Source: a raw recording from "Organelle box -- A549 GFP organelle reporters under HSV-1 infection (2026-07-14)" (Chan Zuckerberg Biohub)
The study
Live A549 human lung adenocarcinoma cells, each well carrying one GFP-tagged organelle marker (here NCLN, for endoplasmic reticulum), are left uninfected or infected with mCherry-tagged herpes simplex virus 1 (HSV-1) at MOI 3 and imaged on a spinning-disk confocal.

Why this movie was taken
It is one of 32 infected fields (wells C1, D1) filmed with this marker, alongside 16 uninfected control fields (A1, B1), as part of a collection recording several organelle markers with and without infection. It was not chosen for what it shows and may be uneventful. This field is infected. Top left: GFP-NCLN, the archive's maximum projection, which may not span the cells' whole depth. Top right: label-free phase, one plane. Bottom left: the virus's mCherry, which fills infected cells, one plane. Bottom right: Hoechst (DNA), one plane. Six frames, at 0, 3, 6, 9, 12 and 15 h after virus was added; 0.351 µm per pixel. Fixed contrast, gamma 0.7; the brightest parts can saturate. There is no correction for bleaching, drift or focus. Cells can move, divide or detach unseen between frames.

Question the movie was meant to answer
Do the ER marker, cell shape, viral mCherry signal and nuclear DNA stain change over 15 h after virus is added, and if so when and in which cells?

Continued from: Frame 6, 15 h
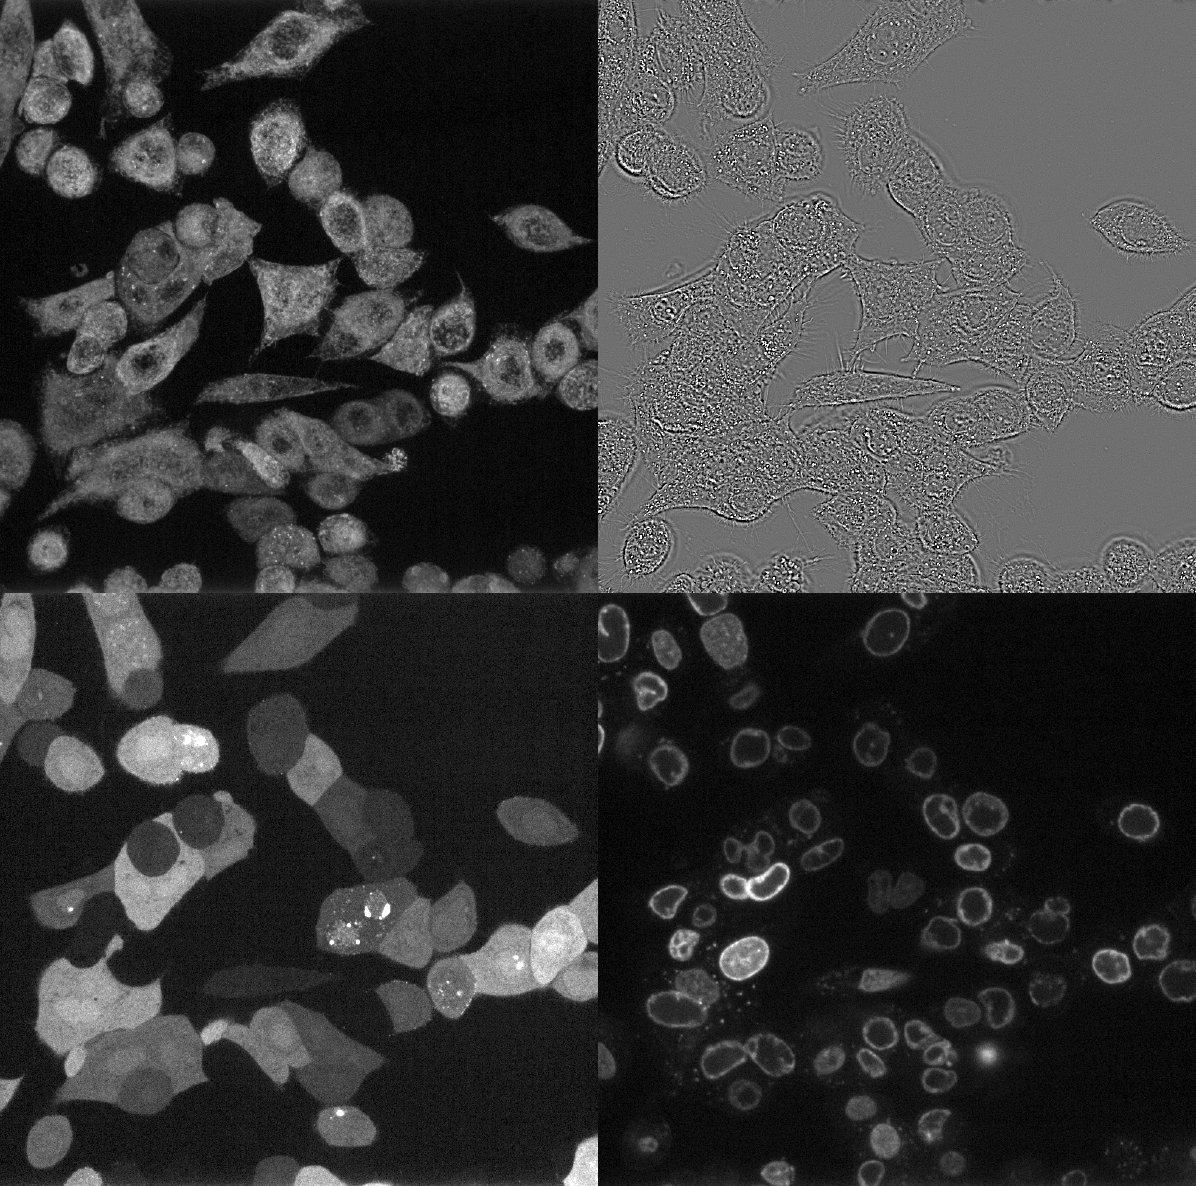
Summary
HSV-1 delivers its genome to the nucleus, makes viral proteins using the host's machinery and is known to build replication compartments there, while the NCLN-marked ER supports membrane-protein synthesis. At 0 h these A549 cells formed a spread island without mCherry. By 3 h many had retracted, although only two showed faint viral expression; one mCherry-negative cell was probably in prometaphase. About a dozen cells expressed mCherry at 6 h, two dozen at 9 h and over 80% by 15 h. In Vero cells at MOI 5, most reporter onsets came 100–300 minutes after warming (PMC5671993), so the 9–15 h onsets here are late and could be slow infections or spread from neighbours.

In most infected cells, DNA moved from a textured, filled pattern to a thin rim around a dim centre, in spread as well as rounded cells. This fits replication compartments displacing chromatin (PMC6832731), though no viral marker confirms them. Meanwhile the island broke up into rounded cells, spindles and spread patches, and nuclear number stayed near 60 while uninfected fields gained nuclei.

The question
Viral mCherry clearly changes: absent at 0 h, faint in two cells at 3 h, widespread by 15 h. DNA rims follow it: at 15 h in 30 of 44 mCherry-positive nuclei measured and none of 13 negative ones, and in at most 3 of 61 nuclei in any 0–15 h frame of three uninfected fields. A few nuclei gain rims before clear mCherry. Cell shape changes by 3 h, usually before mCherry; cells cover 70% of the field at 0 h and about 41% at 15 h, whereas all three uninfected fields spread further. Retraction thus goes with infection, though virus and other inoculum effects are not separated. NCLN follows shape; coarse patches suggest ER remodelling in one cell. Its brightness per cell area falls by about a quarter from 3 to 15 h here and in two uninfected fields, and is similar in mCherry-positive and -negative cells, so no viral loss is shown. Hoechst dimming cannot be separated from bleaching, focus or nuclei leaving the plane.

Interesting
1. An elongated cell left of centre stays mCherry-negative through 15 h and keeps a bright, filled nucleus while rim-bearing infected cells surround it. It may have escaped infection or be restricting it. I am confident of the contrast, not the cause. Staining for incoming genomes and ICP4 would distinguish these.

2. Many cells round up hours before mCherry appears, unlike uninfected fields, and some nuclei remodel before it too. Early viral proteins acting below reporter detection are likely; signals from neighbours or inoculum components remain possible. UV-inactivated virus or acyclovir would test this.

3. mCherry foci lie inside rimmed nuclei from 6 h, largest in one cell on the right at 15 h; other puncta are cytoplasmic. Nuclear position is clear, identity unknown: replication compartments, or nuclear aggregates such as HSV-1 forms in other work (PMC12204162). Co-staining for ICP8 and a chaperone such as Hsc70 would separate these.

